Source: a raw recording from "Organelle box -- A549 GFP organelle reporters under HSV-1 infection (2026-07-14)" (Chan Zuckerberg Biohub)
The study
Live A549 human lung adenocarcinoma cells, each well carrying one GFP-tagged organelle marker, are left uninfected or infected with mCherry-tagged herpes simplex virus 1 at MOI 3 and imaged on a spinning-disk confocal.

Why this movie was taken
It is one of 18 uninfected control fields for this marker, filmed alongside 32 infected fields; it was not chosen for what it shows. Top left: GFP marker, archived as EDC4 (P-bodies). The name is doubtful: the archive's lines may have been swapped, and it may be ATG101 (autophagosome formation sites). Top right: label-free phase, one plane. Bottom left: viral mCherry channel, one plane; no virus was added to this well. Bottom right: Hoechst (DNA), one plane. Seven frames, at 0, 3, 6, 9, 12, 15 and 18 h after virus was added to the infected wells; 0.351 µm per pixel. GFP is a maximum projection that may not span the cells' whole depth. Fluorescence is shown with gamma 0.7 and fixed contrast; the brightest parts can saturate. Bleaching, drift and focus are not corrected. Cells can move, divide or detach unseen between frames.

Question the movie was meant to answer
How do the GFP marker, cell shape and nuclei look over 18 h without infection, for comparison with infected wells?

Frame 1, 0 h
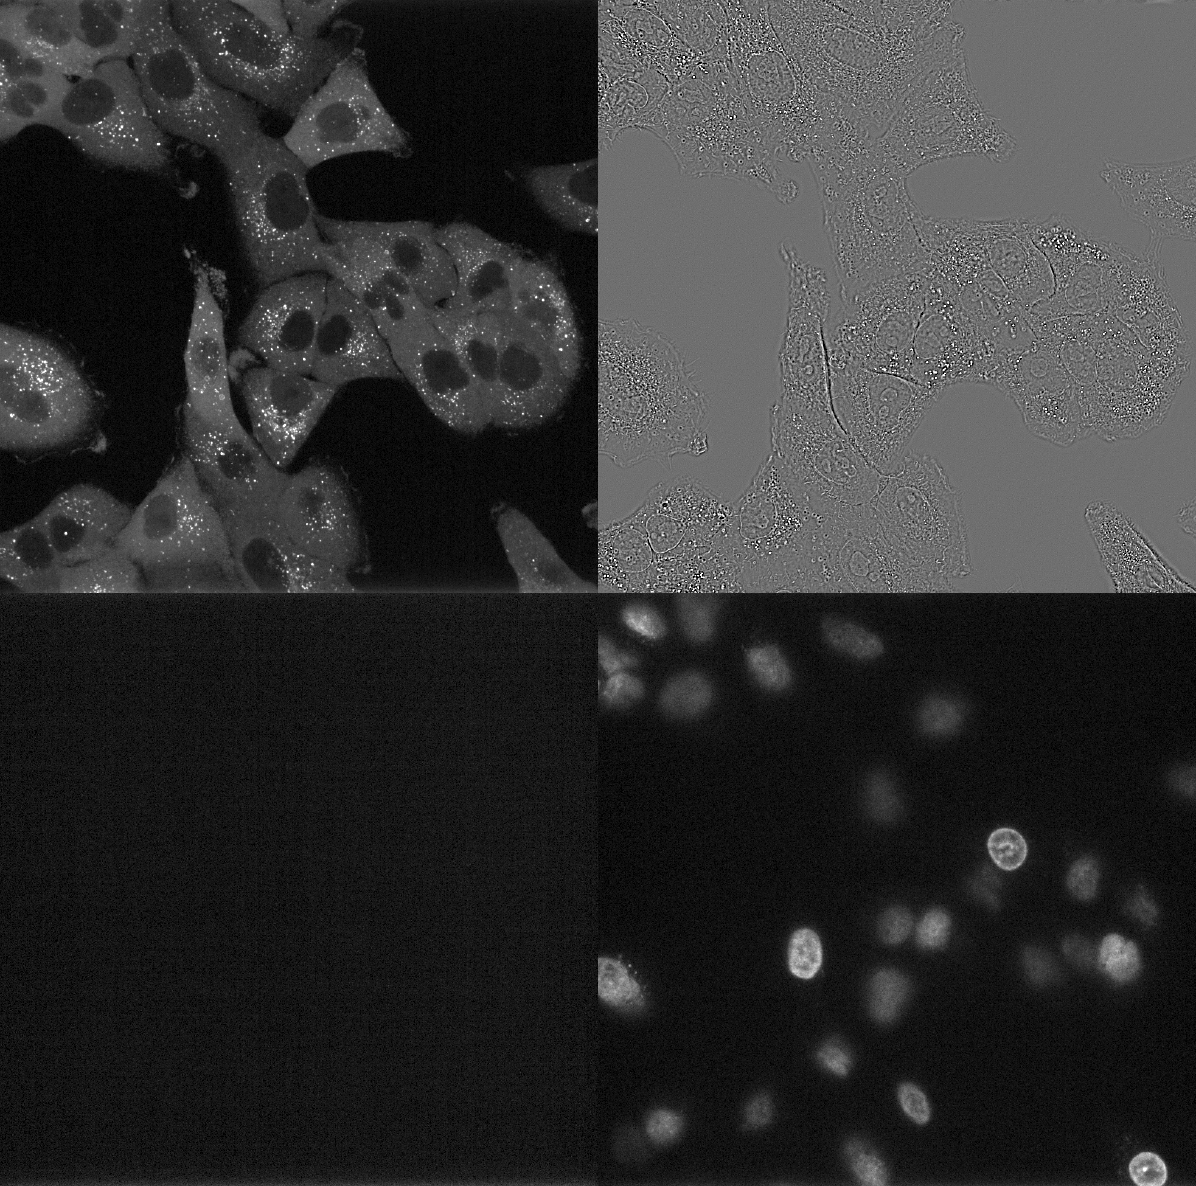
These A549 cells are epithelial-derived tumour cells that adhere, crawl and divide, and here they grow as islands joined along shared borders, with open substrate left to spread into. A GFP-tagged protein reports one compartment in each cell. If it is EDC4, the puncta are P-bodies, membraneless condensates where EDC4 scaffolds mRNA decapping and stores repressed transcripts. If it is ATG101, part of the ULK1 complex, puncta would mark sites where autophagosomes begin, which are usually sparse in fed cells. Without virus, this field shows how much the marker, cell shape and nuclei vary on their own over 18 h.

The cells look healthy and mostly in interphase: they are flat and well spread, with thin ruffled or retracting margins at free edges, and Hoechst shows intact oval nuclei with no obvious mitotic figures. Differences in nuclear sharpness largely reflect the single plane. The marker has a diffuse cytosolic pool, largely excluded from nuclei, plus dozens of puncta in many cells, often gathered on one side of the nucleus. That clustering probably reflects organelle-rich cytoplasm near the microtubule-organising centre, and neither candidate identity is settled by it. Puncta number and diffuse level already differ between neighbours. The viral mCherry channel shows only background, as expected without infection.

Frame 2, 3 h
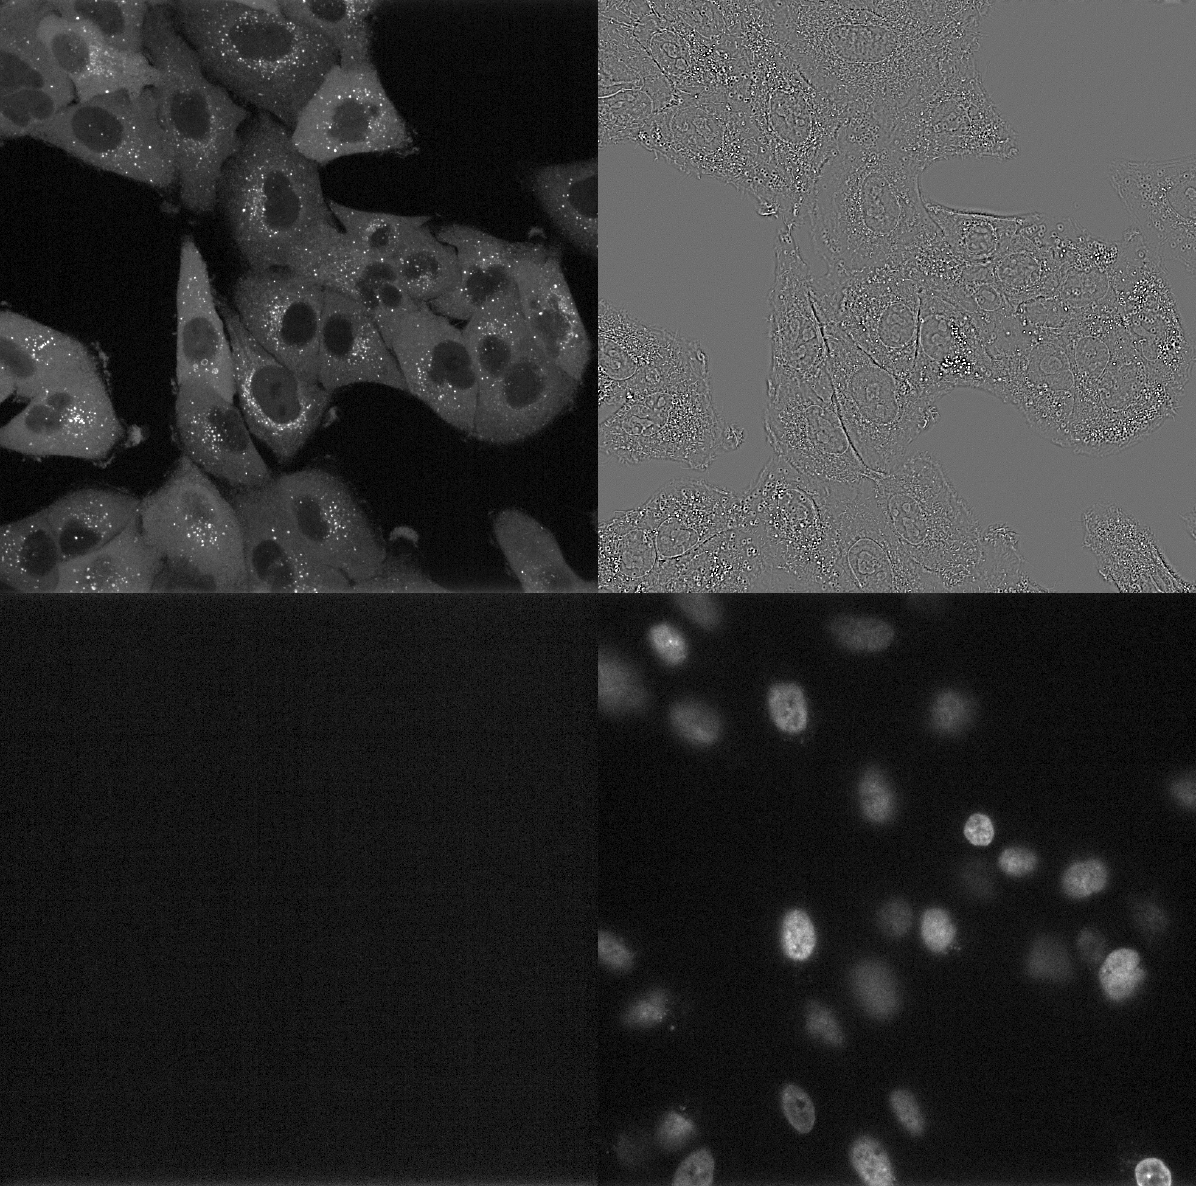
The control cells keep cycling and crawling. In the right-hand island, one cell probably divided: its rounded nucleus, with a sharp Hoechst rim and coarse chromatin at 0 h, is replaced by two smaller nuclei side by side, each in cytoplasm containing the marker. That earlier texture could have been late G2 or early prophase, though focus alone can sharpen a rim, and mitosis itself fell between frames. The cell at the left edge also gives way to two nuclei, but there a neighbour may have moved into view.

Elsewhere, actin-driven spreading and retraction probably reshape the islands. The strap-like cell linking the upper and central groups broadens, and an upper cell sends a narrow process down to the tip of the spindle-shaped cell, almost closing the gap.

Puncta shift around nuclei, in one central cell forming a clearer perinuclear arc, but they also thin out across the field: about a quarter fewer per cell area, and roughly a sixth fewer in total, while the diffuse pool falls only about 2%, so bleaching is unlikely. Three other uninfected fields lose a fifth to a quarter too. Settling after handling or flattening of the cells could explain it. In the spindle-shaped cell the marker outlines a hollow ring about 2 µm across, which looks more like a coated vesicle than a solid P-body.

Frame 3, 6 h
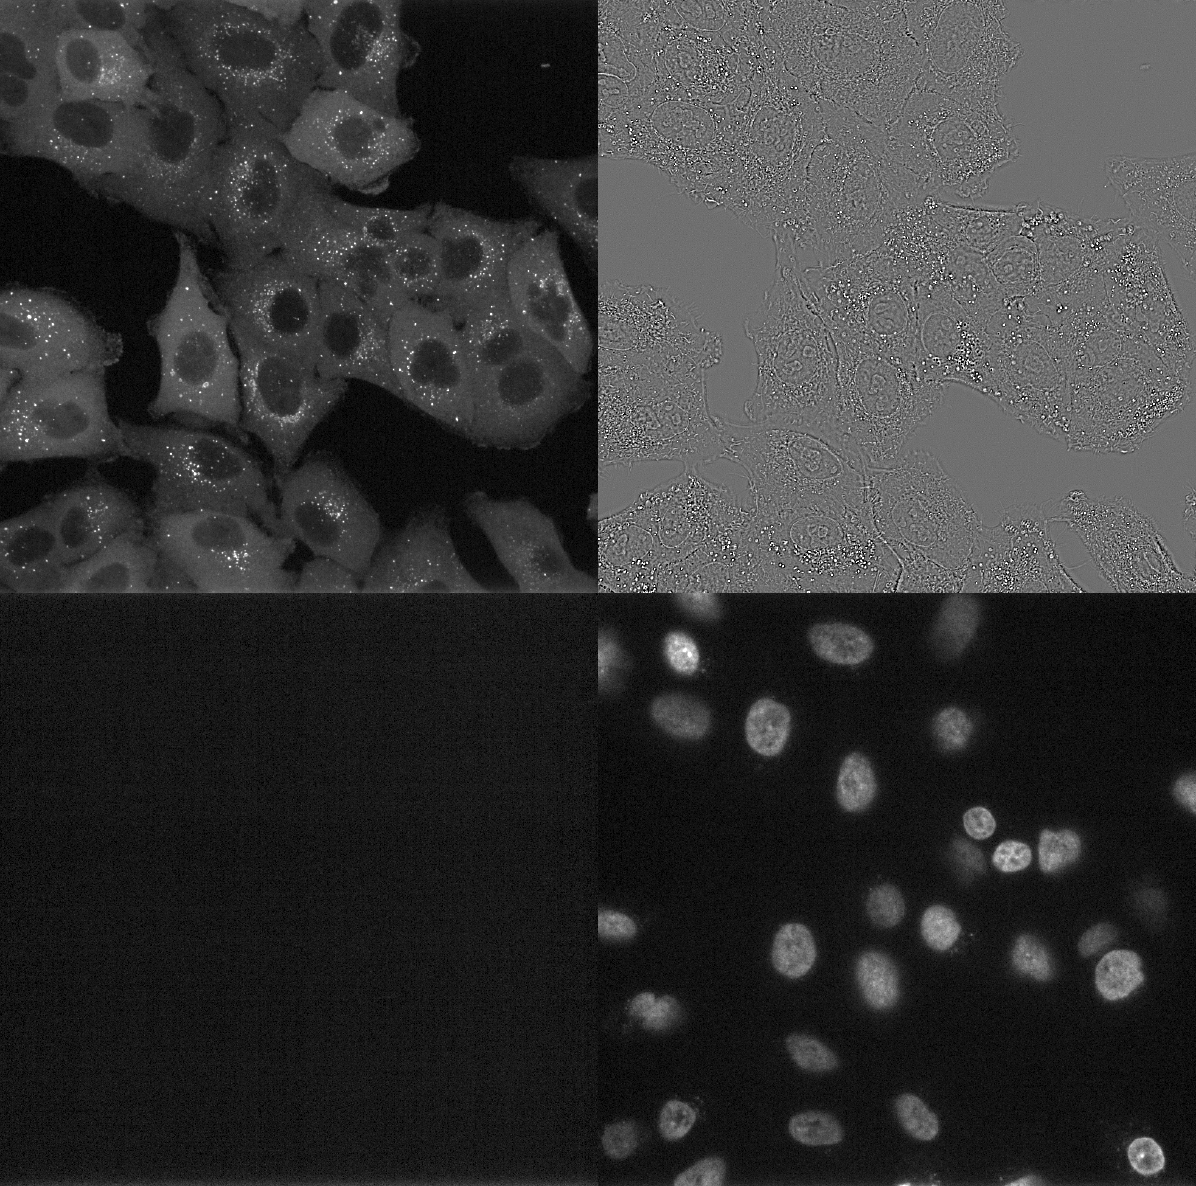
The islands spread and rearrange over these three hours, as cells swap contacts and extend over open substrate; cell cover rises from about 59% to 68% of the field. The spindle-shaped cell shows this best: it broadens into a kite with a wide free margin, and its nucleus widens too, from about 125 to 175 µm² in cross-section. A spreading cell's actin network probably presses the nucleus flatter, although growth before division would also enlarge it and better focus sharpens many nuclei here. The cell that had tapered below it shifts downward, turns sideways and reaches the left-hand pair. Above, the strap-like cell and its neighbour now form a broader, more continuous sheet.

The left-hand pair now has a clear border between its cells, but one nucleus is lobed and the other oval, so recent division remains unproven. A notched nucleus also appears in the right-hand island, showing that irregular nuclei occur without virus. No complete mitotic figure is in view, though a sliver of very bright chromatin at the lower edge may belong to one.

Puncta remain mostly perinuclear, tightly clustered in some cells and scattered in others. Their total barely changes while the cells cover more area, so they are slightly sparser per area.

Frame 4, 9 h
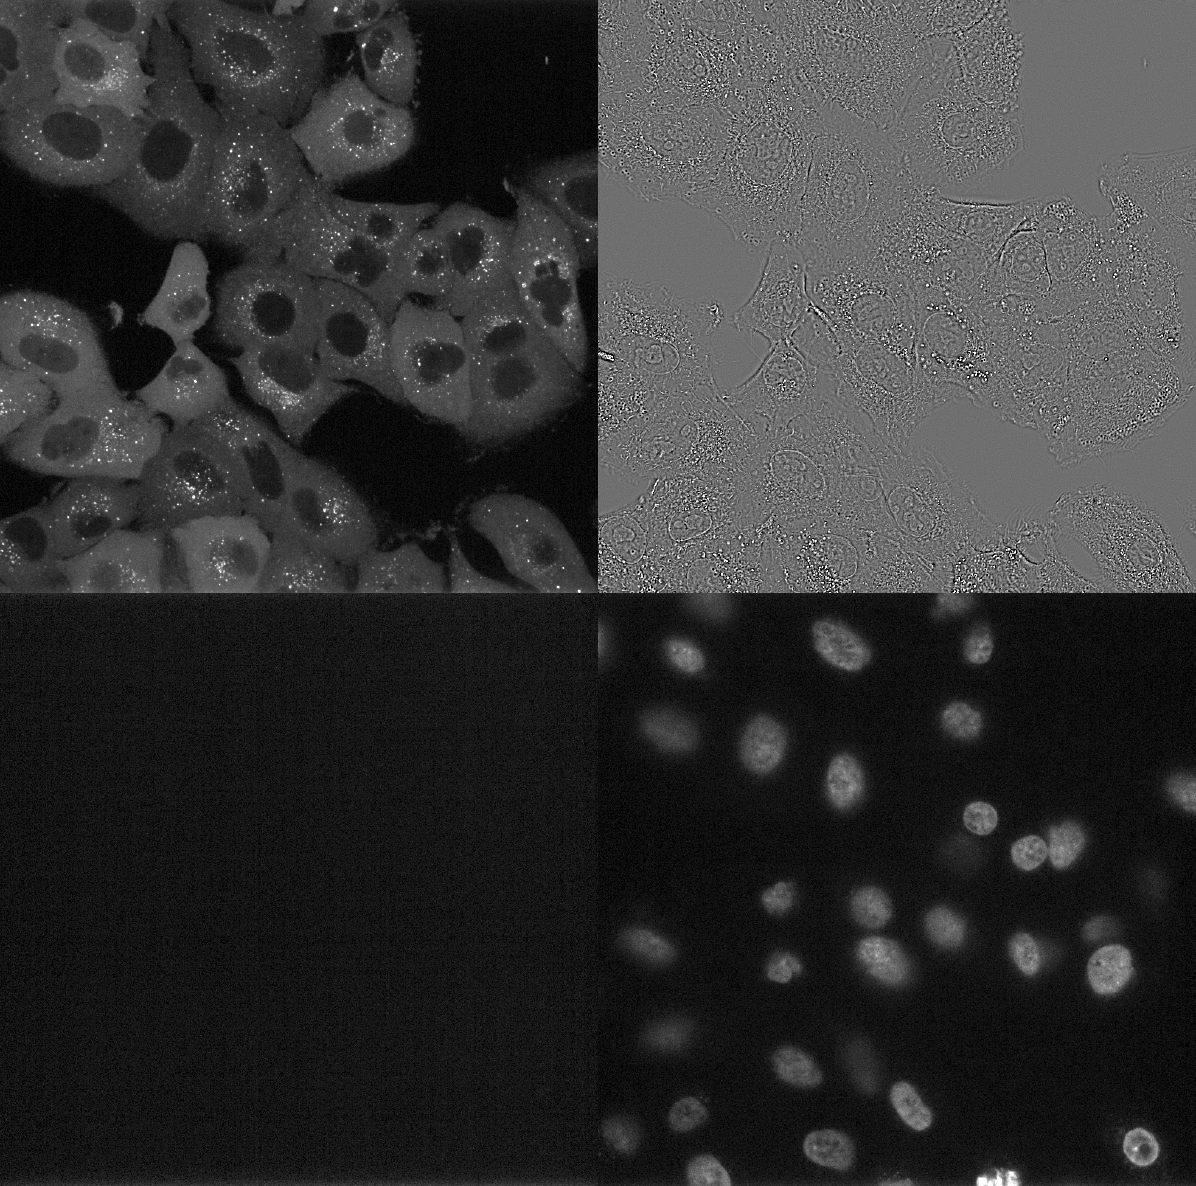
The kite-shaped cell has divided. In its place sit two small cells joined by a narrow waist, probably an intercellular bridge from late cytokinesis, each with a compact, lobed nucleus expected as envelopes re-form around decondensing chromatin. Rounding and the spindle stage fell between frames; the daughters are already re-spreading.

The daughters carry about 10 and 6 distinct puncta where their mother held about 17, so together they match her, and per area neither is poorer. The lower one simply holds more. If puncta dissolved at mitosis they have already re-formed, which P-bodies are known to do within minutes of nuclear envelope assembly (PMC3534667); autophagosome initiation is likewise shut off in mitosis and restored once division is complete (PMC7138195), so this does not identify the marker. The upper-right cell also gives way to two smaller nuclei, probably another division; its daughters keep bright puncta. Intensely bright, clumped chromatin at the lower edge could be mitotic or dying; the field cuts it off.

Elsewhere puncta persist without a field-wide shift over this interval, and the right-hand island's small nuclei remain intact, with smoother chromatin in one.

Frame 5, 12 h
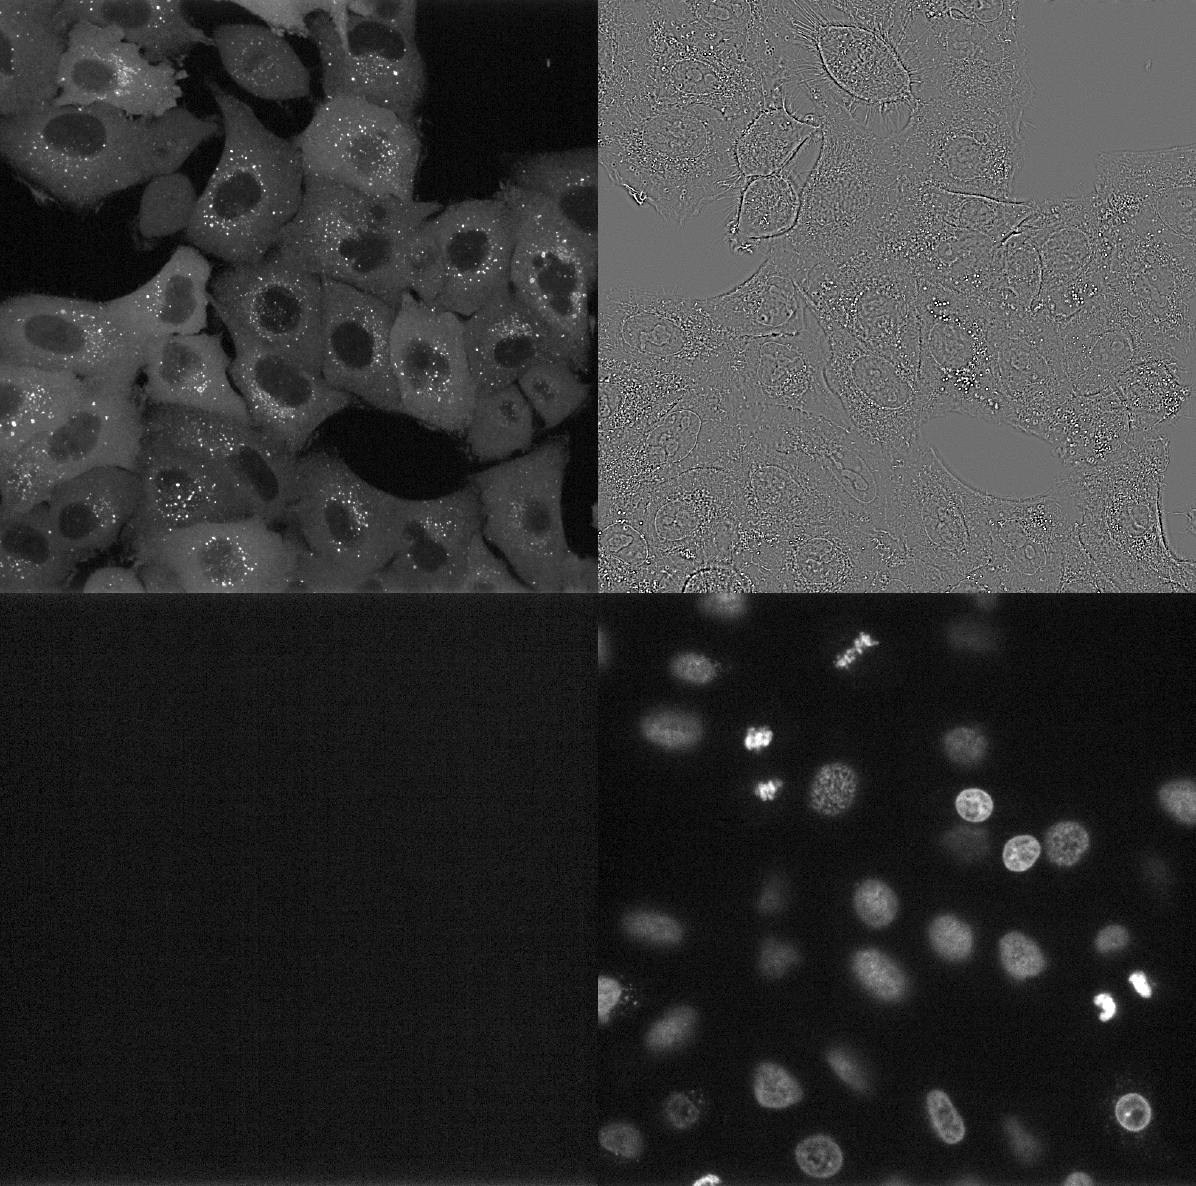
Mitosis is caught directly, and it visibly disperses the marker. The upper-central cell is in metaphase: its chromosomes line up in one plate seen edge-on, while retraction fibres hold its drawn-in body to the substrate. Below and left, one large cell has become two small cells, each with a condensed chromatin mass, so late anaphase or telophase. A right-island cell has also divided into two, both with compact chromatin. A fourth, rounded cell with condensed chromatin is cut off by the lower edge.

The metaphase cell is the best test: about 48 distinct puncta at 9 h fall to 2, with some 20 faint ones left. The left telophase pair keeps almost none, from a mother with about 27 mostly dim puncta. The right pair shows only faint specks, but its mother already had few, about 11 at the same sensitivity, so it says little about loss. The kite-shaped cell's daughters are now separated and better spread, with larger nuclei; the lower one holds somewhat more puncta than at 9 h. Together this suggests disassembly in mitosis, though rounding can blur puncta and either candidate could behave this way.

Interphase neighbours keep their puncta. Spreading cells now nearly enclose the lower gap.

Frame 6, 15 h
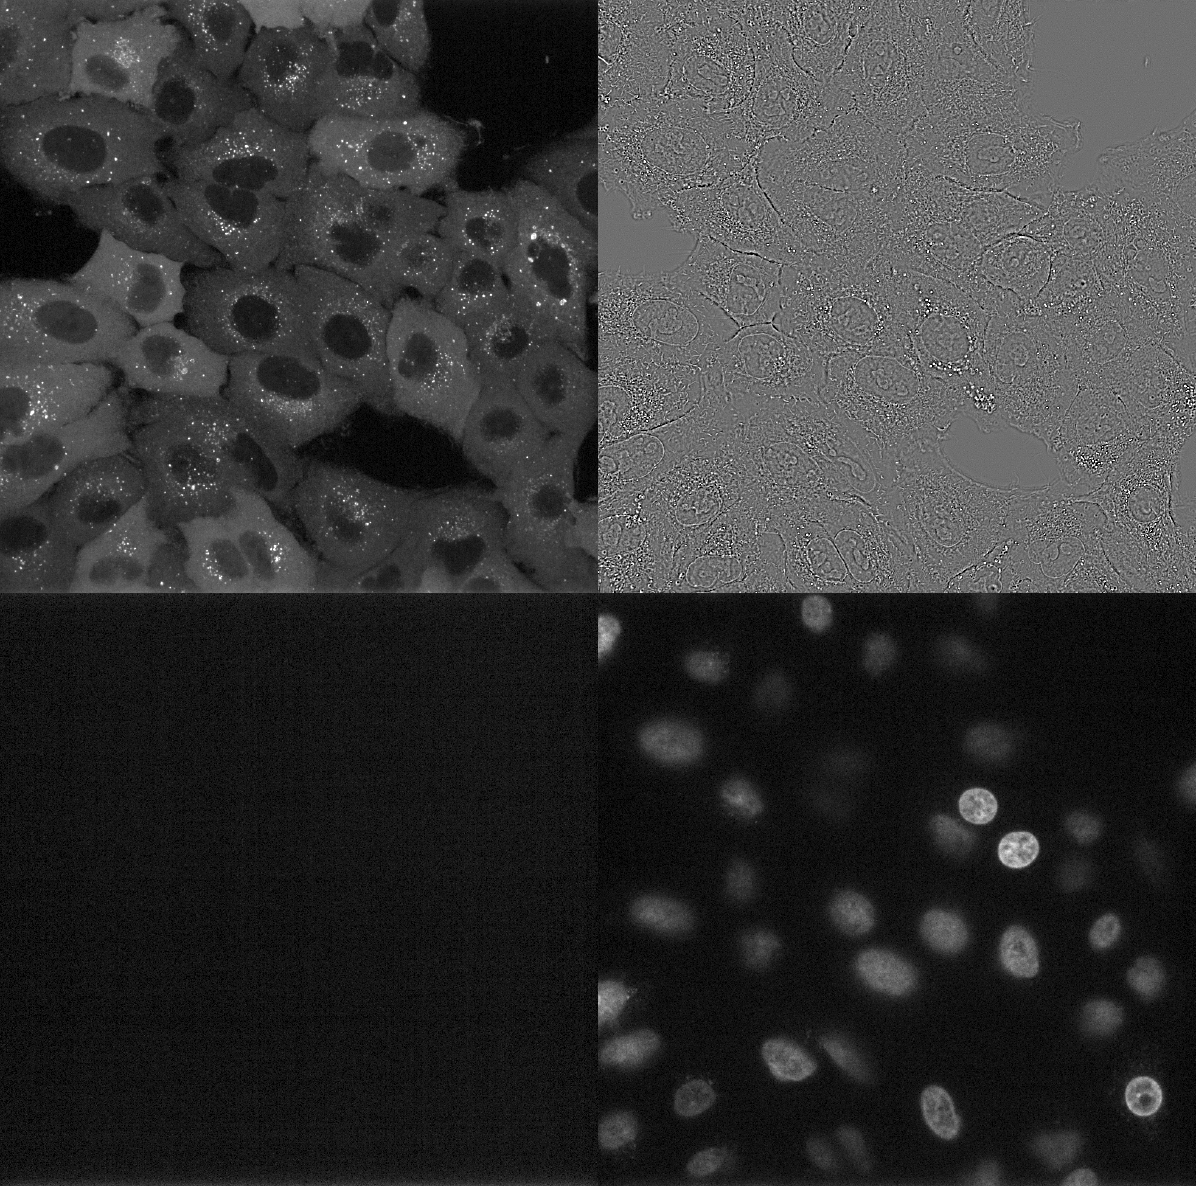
The mitotic wave is passing: the metaphase cell and both dividing pairs from 12 h now show decondensed interphase nuclei, and no condensed chromosomes remain visible. The daughters have flattened and spread, filling much of the upper-left gap.

Three more cells probably divided, each replaced by two adjacent nuclei: one beside the former left telophase pair, one in the right island and one at the lower edge. All three had coarse, granular chromatin at 12 h, so that texture was probably late G2 or prophase. The lower-edge pair shows no clear border, so cytokinesis may be unfinished there.

Puncta return quickly, roughly to each mother's level. The metaphase cell's daughters now hold about 40 distinct puncta between them, against 48 in their mother at 9 h. The newest pair beside the left telophase pair has about as many as its mother, and in two of the newest pairs puncta lie mostly on the nuclei's outward sides, probably near the centrosomes left by the spindle poles. The right pair from 12 h stays mostly diffuse and the left pair has few puncta, but their mothers were poor in puncta too, so slow recovery need not be invoked. In U2OS cells P-body numbers before and after division were not correlated (PMC3534667); here only a few families can be compared. Interphase neighbours keep their puncta.

